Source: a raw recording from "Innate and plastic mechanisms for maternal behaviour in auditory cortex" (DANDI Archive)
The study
Virgin female mice can learn to retrieve isolated pups while co-housed with a mother and litter. The authors imaged calcium in excitatory or inhibitory neurons of female auditory cortex during pure tones, pup distress calls and calls morphed to be faster or slower. They ask how much cortical sensitivity to calls is innate and how experience and oxytocin shape it.

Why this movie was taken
It is one of many recordings made across naive, first-retrieval and later stages. Mouse NV21 (C57BL/6), a co-housed virgin, had just begun retrieving. Two-photon imaging in vivo shows a calcium indicator (type not recorded) in excitatory neurons; brighter means more calcium. Tempo-morphed pup calls were played; the session label suggests call 51f, listed as a prototype. Sound times are not stored, so no change can be tied to a call. One grey panel; 232 frames about 0.26 s apart, 0 to 59.14 s, an excerpt from a 1220-frame recording. Three-frame running mean (0.8 s), light smoothing, fixed contrast, gamma 0.7. No motion or bleaching correction; scale not recorded; picture may be rotated or mirrored. The excerpt was not chosen for its content and may be uneventful.

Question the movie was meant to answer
Which excitatory neurons, if any, change in brightness while morphed calls are played, when, and for how long?

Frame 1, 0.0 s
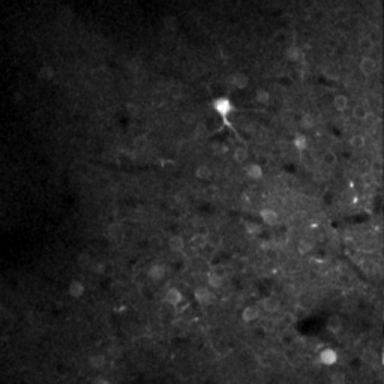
Excitatory neurons of auditory cortex sit here in a living network of dendrites, axons and capillaries. When such a neuron spikes, voltage-gated channels let calcium into the soma. The indicator brightens within a fraction of a second and, in similar recordings, fades over about a second or more as calcium is pumped out, so single spikes may go unseen. The experiment asks which cells respond to pup calls of altered tempo in a virgin female that has just begun retrieving, when oxytocin and experience may be reshaping her cortex.

At this moment most somata are dim. Many are rings, because the indicator fills the cytoplasm but stays out of the nucleus, which suggests healthy cells with low resting calcium. One neuron is far brighter, with its branching dendrites lit, and a round soma near a large vessel is evenly filled. A single frame cannot say whether these two are firing; strong expression, or indicator inside the nucleus of the filled cell, is at least as likely. The diffuse glow between somata is neuropil, small bright spots are probably processes cut in cross-section, and dark, unlabelled tracks are probably blood vessels. Dimness along one flank probably reflects weaker expression or optical access, rather than silent cortex.

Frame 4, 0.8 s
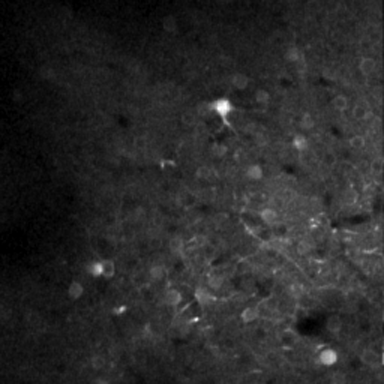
A burst of activity has probably spread through part of this network. In about 0.8 s a soma on the dimmer flank, barely visible at first, brightens roughly ten-fold above its surroundings, and a ring-shaped neighbour becomes visible beside it. Over the same time thin processes light up among the somata farther inward, and the glow between cells grows, most on the lower dimmer side. That glow comes largely from dendrites and axons of labelled neurons, so calcium entering many of them together, through spiking or shared synaptic drive, would explain these changes at once.

Movement in depth fits less well. Unlabelled vessels stay dark and in place, and the filled soma and two other bright somata barely change. Some ringed somata do lose contrast, partly because the neuropil around them brightens, so a small focus change may contribute. The brightest neuron dims slightly and its finest dendrites fade, as expected if calcium is falling from a high level. A fade while surrounding structures stay put would favour firing.

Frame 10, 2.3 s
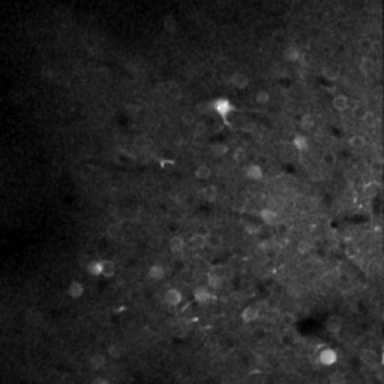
The burst is subsiding as neurons and their processes clear calcium. The ring-shaped neighbour on the dimmer flank peaks near 1.3 s and has lost over half its signal by 2.3 s. Its bright partner peaks near 1.0 s and falls more slowly, still retaining about three-quarters of its peak. Different spike numbers, or different amounts of indicator and calcium buffering, could give two neighbours such different decays. The lit processes between cells also peak around 1.0 to 1.5 s and dim where they lie, and the neuropil glow returns to about its starting level by 2 s.

Vessels and steady somata keep their sharpness and position throughout, so the cells rose and fell within nearly the same plane. This is the fade in place that favours firing. Rings become clearer mainly as the glow around them subsides, though slight refocusing may add to it. The brightest neuron continues a gradual decline, while the filled soma by the large vessel is steady.

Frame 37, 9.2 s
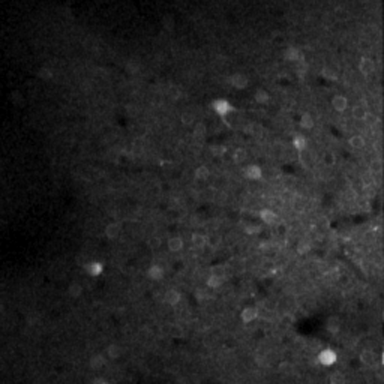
The soma on the dimmer flank has probably fired a second burst. Its first signal decays smoothly over about five seconds to near background by 7 s. It then climbs about six-fold by 8.4 s and is just past its peak at 9.2 s. The ring-shaped neighbour, already back to background by about 4.5 s, does not return with it, and the large vessel and most nearby somata change little. Calcium entering this one cell faster than it can be cleared explains such a selective rise, although no link to a call can be made.

Calcium falls elsewhere. The brightest neuron has lost about half its starting signal, with a partial rebound at 7 to 8 s, suggesting that a sustained active state is subsiding. The lower pair of somata brightens to about 2.8 s and then fades over several seconds while focus holds, so clearance is likelier than movement. The filled soma by the vessel rises by nearly half at 3 to 4 s and sinks back by about 8 s, so its indicator can still report a transient. A hook-shaped process fades and partly returns near 8 s, when focus wavers slightly.

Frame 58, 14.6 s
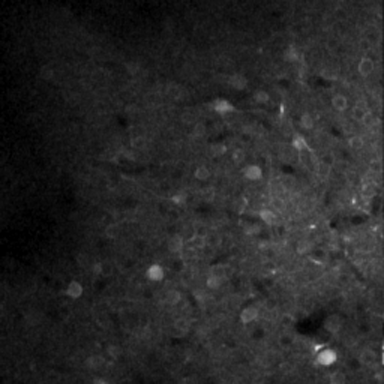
Two excitatory neurons on the dimmer flank have probably fired in succession. The soma discussed earlier loses about a third of its signal by 10.2 s and about two-thirds by 11.5 s, and is almost gone by 14.6 s. Meanwhile, a dim soma farther inward brightens about four-fold between 9.5 and 10.5 s, while the surrounding rings and vessels look much as before. Thin curved processes light up below it in the same frames and are probably its dendrites carrying calcium. It decays to about 13.8 s and then brightens modestly again, probably with a second, smaller burst.

Around 11.5 to 12 s, and again from about 13.5 s, the neuropil brightens in every part of the field, by roughly a tenth to a fifth in the first rise. Bright dendrite segments appear with it, one of them branched and below a soma that does not change. Vessels stay sharp, so shared dendritic calcium is likelier than a new plane. A third, ring-shaped soma beside the first brightens during the second rise, probably firing too. The brightest neuron slides to about a quarter of its starting signal.

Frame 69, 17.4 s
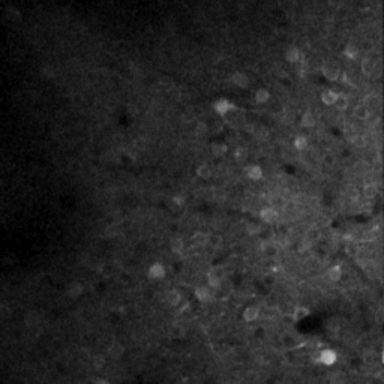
The third excitatory neuron on the dimmer flank has probably fired: its ring-shaped soma peaks at 15.1 to 15.4 s, then falls with a time constant of about a second to a quarter of its peak by 17.4 s. That fits calcium being cleared after a burst. The neuropil glow peaks across the field at the same moment, and the bright processes that had appeared dim over about a second, so dendritic calcium is probably being cleared with it. The second neuron, farther inward, returns partway toward its earlier level.

The tissue does move briefly at 15.9 to 16.1 s, when vessels and rings blur together. The brightest neuron regains its lower dendrite and brightens then, and a neighbouring soma rounds up, so these changes are probably refocusing. Focus is largely restored by 16.9 to 17.4 s, when a bright ring emerges beside one seen earlier and a faint one beside the large vessel. The first brightens without its touching partner, so firing is at least as likely as the slow drift of tissue also under way.

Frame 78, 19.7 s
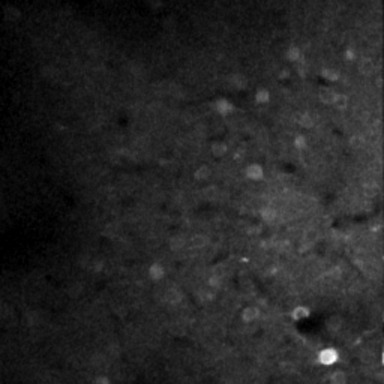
A small group of excitatory neurons on the brighter flank has probably fired together near 18 s. A compact soma next to the initially brightest neuron gains about two and a half times its signal by 18.2 s. The ring touching another ring, a soma farther up that flank and one above the large vessel brighten with it, while the neuropil glow rises across the field. Most of that signal is gone by 19.7 s in the ring, and nearly half in the compact soma, as clearance would predict.

The tissue moves at 18.4 to 18.9 s, when vessels and rings blur together. Blur should dim these cells rather than brighten them, but it mixes with their decay. The soma above the large vessel gives way to an elongated process, so movement explains part of its loss. The ring bordering the vessel brightens abruptly by 18.9 s, just as neurites below the vessel vanish, so refocusing probably contributes there too. From 18.9 s the filled soma by the vessel also brightens steadily, gaining about three-quarters by 19.7 s. Calcium entry or a better-centred plane could explain this.

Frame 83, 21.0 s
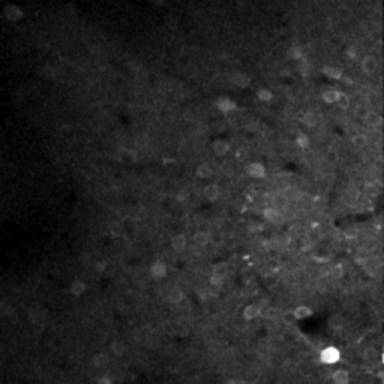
The filled soma by the large vessel has probably entered a high-calcium state. By 20.2 s it is about twice as bright as at 18.4 s, and it stays there. As it brightens, processes light up on opposite sides of it, one running along the vessel and clearest at about 20.2 to 20.5 s. A soma and its dendrites brightening together is what spiking would produce. Focus is still recovering from the recent movement, so a better-centred plane may add to the rise.

From 20.5 s small bright spots, probably dendrites or axons cut across, appear in the neuropil, whose glow rises by about a tenth across the field by 21.0 s. Shared activity in processes would explain this, while the sharper rings probably reflect recovering focus. One of two touching ring-shaped somata on the brighter flank brightens again from 20.7 to 21.0 s while its partner changes little, so another burst is likely. The vessel-side ring dims modestly as its outline flattens, so calcium clearance cannot be separated from movement. The initially brightest neuron remains dim.

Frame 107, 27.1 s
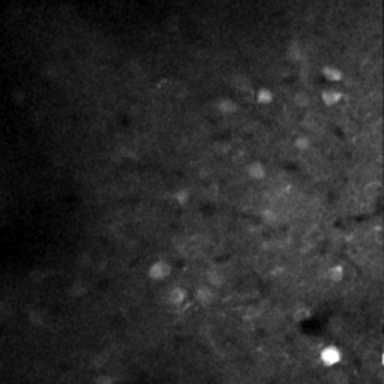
Several excitatory neurons have probably fired in turn. The compact soma next to the initially brightest neuron climbs about four-fold from 21.0 to 24.1 s, in steps that suggest successive bursts, then eases. The ring beside the large vessel rises about four-fold between 22.3 and 23.3 s and decays over two to three seconds, while the ring next to it keeps nearly the same brightness. A second ring, nearer the dimmer flank, is faint at 23.8 s, peaks at 24.8 s and has lost about half by 26.1 s. A soma just below the filled one peaks near 22.8 s. Vessels stay sharp during these events, so calcium entry followed by clearance explains them better than movement. The filled soma stays bright.

A third soma, above the vessel, peaks at 21.8 s and is less than half as bright by 23.3 s, when only a fragment remains, so movement may contribute. By 26.9 to 27.1 s the tissue has moved: vessels blur, both vessel-side rings fade together and other somata enlarge. A rounded soma lower on the dimmer side brightens then, so firing and refocusing overlap.

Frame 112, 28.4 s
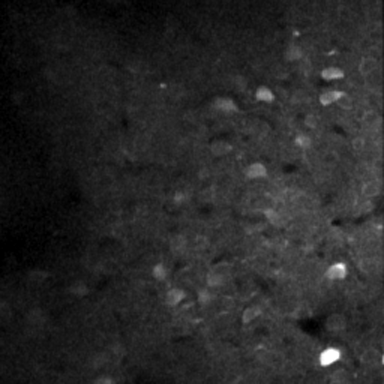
An excitatory neuron on the brighter flank, a short way above the large vessel, has probably fired. Its soma brightens about four-fold between 26.9 and 27.4 s and peaks near 27.9 s, with a thin process beneath it that may be a dendrite carrying calcium. It is only slightly dimmer at 28.4 s. The rise belongs to a wider event. Around 27.4 s the neuropil glow is higher in every part of the field, by roughly an eighth to a fifth, and bright processes appear among the somata. The rounded soma lower on the dimmer side peaks too, then fades within a second, as a brief burst would.

Vessels are reasonably sharp at 27.6 s, so shared activity explains the peak better than refocusing, although the movement just before it may have aided some rises. By 28.2 to 28.4 s vessels and rings blur again. The firing candidate broadens, another soma gains a dome-like outline and the brightest neuron of the start looks angular. Such widespread changes in shape suggest new planes through cells, so the fading of the vessel-side ring cannot be read as clearance alone.

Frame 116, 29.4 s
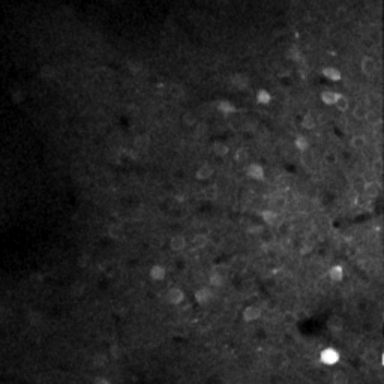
The cortex is probably settling after its brief movement, and the last burst is subsiding. From about 28.9 s, thin cytoplasmic rings around dark nuclei emerge in widely separated places, including one touching a bright soma on the upper brighter flank, and vessels sharpen with them. At the same time the initially brightest neuron changes from angular to rounder, and a rounded soma lower on the dimmer side fills out. Firing could brighten some of these cells, but it would not reshape so many at once. Their thin rims and dim centres suggest cells at low resting calcium.

The candidate above the large vessel loses about two-fifths of its signal between 28.4 and 29.4 s, as the neuropil glow also falls. Calcium clearance fits this decline and its timing, which supports the burst. However, the soma narrows and loses its broad flank as focus returns, so a new plane through the cell may account for part of the loss. No neuron gives convincing evidence of a new burst.

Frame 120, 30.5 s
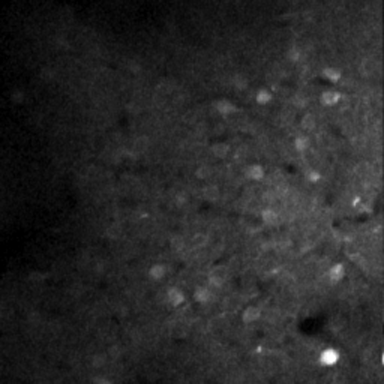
A new wave of activity is probably starting. From about 30.0 s the neuropil glow rises across the field, and two bright structures appear with it. A compact spot on the brighter flank is absent at 30.0 s, faint at 30.2 s and bright at 30.5 s, a rise fast enough for calcium entering after a burst. Its small size suggests the tip of a soma or a thick dendrite. A short process beside the smaller elongated vessel also brightens and lengthens, and is probably a dendrite or axon gaining calcium. The candidate above the large vessel stops fading and begins to brighten again.

Movement in depth may contribute. Ringed somata along the brighter flank persist to about 30.0 s, fade by 30.2 s and are mostly lost at 30.5 s, together with a small unlabelled gap that is probably a capillary. Brighter surrounding neuropil would hide both rings and capillary, but a shift of the plane could do the same. Larger vessels lose only a little contrast, so any shift is modest.

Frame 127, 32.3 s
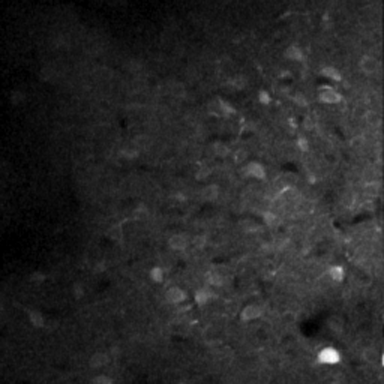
The wave of activity peaks and then clears. The neuropil glow is highest at about 31.0 s, roughly a fifth above its level at 29.7 s in all parts of the field. The compact spot peaks with it and falls to about a third by 32.3 s, a time course typical of calcium clearance after a burst. The short process by the elongated vessel fades over the same period. The candidate above the large vessel brightens to about 31.5 s and then eases, so it has probably fired again. A faint strand joins the spot to a soma above it and is probably a dendrite, which leaves open whether the spot is a small soma cap or a thickened process.

The tissue also moves. Some otherwise steady somata dim near 31.0 s, and vessels and rings blur at 31.7 to 32.0 s, when a rounded soma on the brighter flank becomes dome-shaped. Rings and thin processes elsewhere then become clearer by 32.3 s. Firing cannot redraw so many cells, so these late changes are probably refocusing, and part of the spot's decline may be too.

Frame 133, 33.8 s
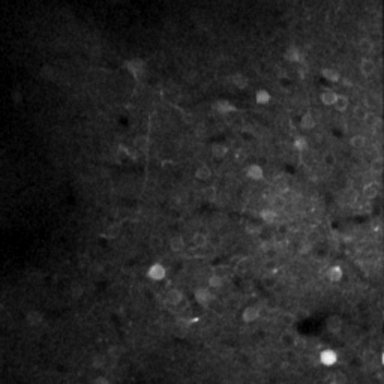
Two excitatory neurons on the dimmer flank have probably begun to fire. Low on that side, the rounded soma changes little to 33.5 s and then brightens sharply by 33.8 s, while keeping nearly the same outline. The somata just beside it do not brighten. Farther up the flank, a branching soma that was near background at 33.0 s becomes clear by 33.5 to 33.8 s, and a long, thin process below it lights along its length with it. Vessels in that area stay sharp and in place, so calcium entering a soma and a dendrite explains this better than a new plane, although the frames do not show the two joined. Neither signal has yet begun to fall.

Movement contributes mainly before this. Until about 33 s vessels are still regaining contrast, the initially brightest neuron changes outline and a ring emerges against a bright soma on the upper brighter flank. The candidate above the large vessel becomes rounder with one bright edge, and its signal shows no clean decay.

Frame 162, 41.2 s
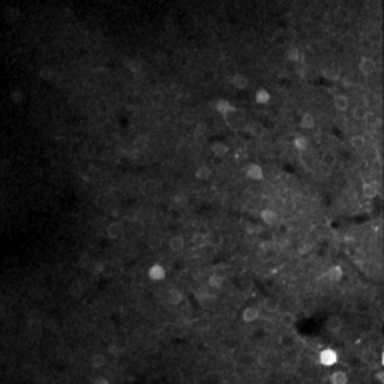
The low, rounded soma on the dimmer side has probably fired again, and its fade supports the burst suggested at 33.8 s. It peaks near 34.3 s, falls to well under half by 37.1 s, rises to its brightest level at 38.1 s and halves again by 40.5 s, with little change in outline. Near 38 s the first neuron on the dimmer flank, silent since about 14 s, brightens in its old position and fades within two seconds, probably in a new burst.

The soma high on the dimmer flank peaks near 34 s and decays by about 36 s, together with the long process. Clearance fits, although vessels blur at 34.6 to 36.1 s. The compact soma on the upper brighter flank more than doubles by 36.4 s, falls by 38.9 s and rises less strongly near 40 s. The candidate above the large vessel peaks near 36.9 and 39.9 s, so repeated firing is likely, though its outline varies. At 39.9 s the initially brightest neuron shows its branching dendrites again, with a slight brightening while focus is imperfect. The filled soma gains about three-quarters between 39.2 and 41.2 s, probably another calcium rise.

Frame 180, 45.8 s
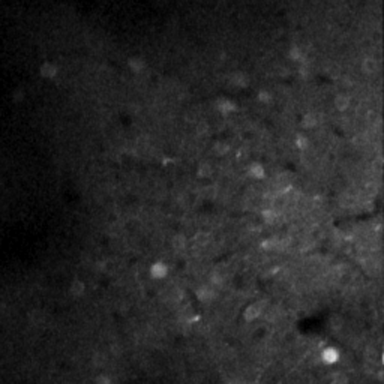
The low, rounded soma on the dimmer side has probably fired a third time. It nearly doubles between 42.0 and 43.0 s, then falls steadily to about half its peak by 45.8 s. High on the dimmer flank, two more neurons probably fire in turn. The inner soma brightens from about 43 s to a peak near 43.8 s, with its long process faintly visible, and the outer one rises about four-fold between 44.3 and 45.3 s with fine processes, then fades by a third. Bright neurites also appear among the somata at 43.5 to 44.3 s and dim soon after, probably carrying calcium. Their staggered timing argues against one change of plane.

The compact soma on the upper brighter flank declines from about 40 s to a faint profile by 45.3 s, as clearance would predict. The filled soma also sinks. The candidate above the large vessel weakens at 44.5 s and is nearly lost by 45.3 s. Tissue shifts sideways and vessels blur at about 45.3 s, so loss of focus may contribute there and to the fading rings.

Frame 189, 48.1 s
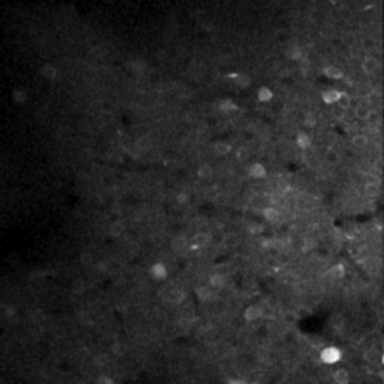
Two excitatory neurons on the upper brighter flank are probably beginning to fire. One soma, touching a ringed neighbour, is near background at 46.3 s, appears by 46.9 s and is strongly bright by 47.9 s, while its partner changes little. The second, farther inward and the compact soma seen earlier, keeps a dim profile to about 47 s and more than doubles by 48.1 s. Another soma just beside this pair also brightens. Calcium entering during spike bursts explains the selective rises; no decay has been seen yet. The neuropil glow rises with them, and a bright neurite appears beside the initially brightest neuron.

Vessels and thin rings sharpen over the same second, after being somewhat blurred at about 47 s, so better focus probably adds to the rises. The two candidates high on the dimmer flank have been fading separately since their peaks near 43.8 and 45.3 s and reach near background around 47 s. Their staggered declines fit calcium clearance better than a shared loss of focus. The filled soma by the large vessel is brightening again.

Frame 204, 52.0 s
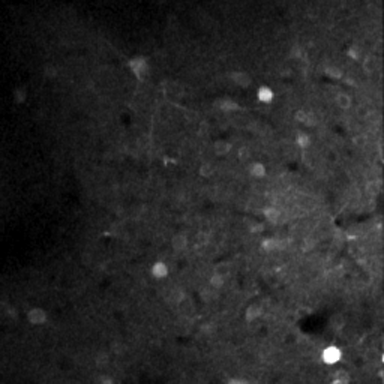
The inward neuron on the upper brighter flank has probably fired strongly. Its soma brightens more than two-fold from its level at 48.1 s, peaks near 50.4 s and stays bright to 52.0 s, while vessels stay sharp. Repeated spiking or slow clearance could sustain this. A thin process, perhaps its dendrite, is clearest at 49.4 s. The neuron touching the ringed cell fades from about 49.4 s and is nearly lost by 52.0 s while its partner remains, as clearance would predict. The candidate above the large vessel also fires, probably: it peaks at about 49.8 s and has lost most of its signal by 51.5 s.

The low, rounded soma on the dimmer side more than doubles between 50.4 and 51.5 s, another likely burst. From about 51.2 s the soma high on the dimmer flank emerges again, and by 52.0 s it shows fine processes, with the same long process below it that lit near 33.8 s. Focus is good, so renewed calcium in that neuron is likelier than passing tissue. The filled soma by the vessel is again near its highest level.

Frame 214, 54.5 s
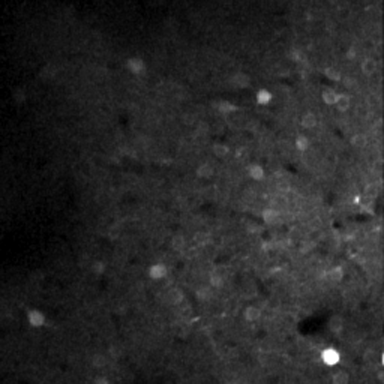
An excitatory neuron low on the outer edge of the dimmer flank has probably fired. Its soma is dim at 53.0 s, brightens about five-fold to a peak at 54.0 s with short processes showing beside it, and is already dimmer by 54.5 s. Calcium entering during a burst and then starting to clear fits this course, and the processes are probably its dendrites. The soma high on the dimmer flank peaks near 52.7 s and loses nearly half its signal by 54.5 s, its fine processes fading first. That decay supports the burst suggested before.

The inward neuron on the upper brighter flank falls to about half its 51.7 s signal by 54.3 s, consistent with clearance, although its outline turns angular while the tissue shifts slightly near 53 s. A compact spot by the small branched vessel rises steeply from 53.5 s to 54.5 s with a process beside it, probably a neurite gaining calcium. The soma touching the ringed neuron and the one above the large vessel also start to brighten again by 54.5 s. Their partners change less, so new bursts are likely, but refocusing after the shift cannot be excluded.

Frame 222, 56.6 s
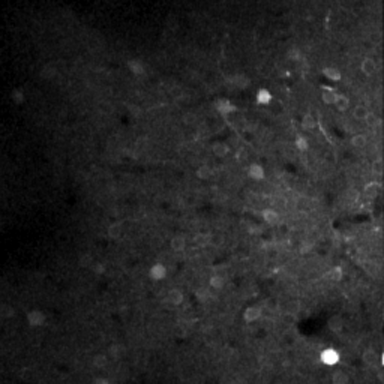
The excitatory neuron low on the outer dimmer flank is probably clearing calcium after its burst. Its soma loses almost two-thirds of its signal between 54.5 and 56.6 s while keeping its place and rounded outline, which strengthens the case for firing. Several others have probably fired meanwhile. The inward neuron on the upper brighter flank rises by about two-thirds from 54.3 to 56.1 s. The soma touching the ringed neuron and the one above the large vessel both peak near 55.5 s, and a soma beside the touching pair peaks with them. The neuropil glow is highest at about 55 s. Vessels are sharp, so the cells' later dimming is largely clearance.

By 56.3 s a curved neurite, a bright bar beside the touching pair and a long process below the initially brightest neuron appear together. That neuron's soma brightens too, so calcium entering it and its dendrite is at least as likely as a change of depth, while the other neurites have no visible soma. The compact spot by the small branched vessel fades from 54.5 s and is nearly lost by 56.6 s, again as clearance would predict.

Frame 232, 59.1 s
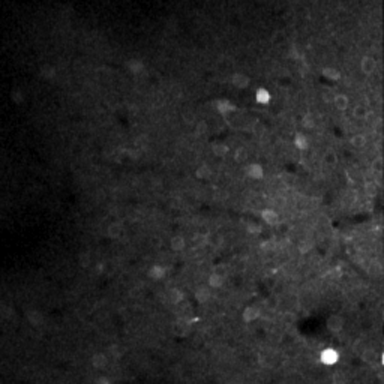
The neuron low on the outer dimmer flank has probably cleared most of the calcium from its burst: its soma keeps fading in place and is close to background by 59.1 s, about five seconds after its peak. The inward neuron on the upper brighter flank behaves differently. It eases to about 58.4 s and then brightens by more than half by 59.1 s, so it has probably fired again and is still strongly active at the end. The filled soma by the large vessel also remains bright.

The other recent signals are fading. The soma touching the ringed neuron drops out by about 57.5 s while its partner remains, and the curved neurite, the long process below the initially brightest neuron and the bright bar dim over one to two seconds. Vessels stay sharp and in place, so clearance probably explains much of this, though slight refocusing may add to it. The low, rounded soma on the dimmer side dims back toward its resting level.

Across the excerpt, strong somatic firing is scattered and mostly staggered, but it sits on brief brightenings of neuropil that recur across the whole field.

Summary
Excitatory neurons in auditory cortex signal by spiking; each burst admits calcium, which the cell then pumps out, so the indicator brightens within a fraction of a second and fades over about one to three seconds. Many scattered somata probably did this here, while most stayed dim rings consistent with low resting calcium. On the dimmer flank, one neuron and its ring-shaped neighbour peaked near 1 s within a burst that also lit many processes, and the same neuron fired again near 9 and 38 s. A second, low and rounded, peaked near 10.5, 34.3, 38.1, 43.0 and 51.5 s, and a third near 15.3 s. A ring beside the large vessel peaked near 23.3 s, another ring at 24.8 s, a soma above the vessel near 27.9 s and several later times, and one low on the outer dimmer flank at 54.0 s. The neuropil brightened by about a tenth to a fifth across the field at several moments, for example 11.8, 15.1, 27.4 and 31.0 s. Depth movement was real but mostly brief, as at 16, 18.5, 28.4, 32 and 35 s.

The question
The movie answers partly. Many excitatory neurons change brightness, singly or in small groups. The clearest isolated events are the first dimmer-flank neuron (near 1 and 9 s, each fading over about five seconds), the rounded neuron's repeated peaks (each fading over one to three seconds), the vessel-side ring (23.3 s, fading to about 27 s) and the outer dimmer-flank neuron (54.0 s, about five seconds). The inward neuron stays active for long periods, from about 22 to 42 s and from 48 s to the end, with repeated peaks. Durations are approximate because repeated bursts and brief movements overlap some decays. Whether any responded to a call, or to its tempo, cannot be answered without sound times. Field-wide activity does occur in neuropil, but most somata do not visibly join it. Weak responses could be missed: with GCaMP6 in visual cortex, population imaging often detected under a tenth of single-spike events (PMC8060029).

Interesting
1. The neuropil rises recur irregularly, with a weak tendency to return about every 3.3 s. They could reflect repeated sounds, network state or movement-linked arousal. Low confidence in the rhythm: a second tempo-call recording from this mouse did not show the same interval. Test: align the full recording with sound times, pupil and movement.

2. The brightest neuron lost about three-quarters of its signal over the first 15 s, while a reference soma was about as bright at the end as at the start. Its brightness also varied several-fold in the second recording of this field. A high-calcium state that subsides is likelier than bleaching or strong expression alone. Moderate confidence. Test: cell-attached recording, with a calcium-independent label.

3. The inward neuron and the filled soma by the large vessel change about eight-fold and two-fold between moments when the tissue lies in almost the same place and is similarly sharp. Long active epochs could reflect persistent firing or behavioural state. Fairly confident of real increases, less so of the cause; the filled soma's display saturates, and a very bright soma beside a similar vessel is also present in this mouse's baseline recording, so strong or nuclear indicator may add to its brightness. Test: a nuclear marker and a dendritic recording, registered to a z-stack.

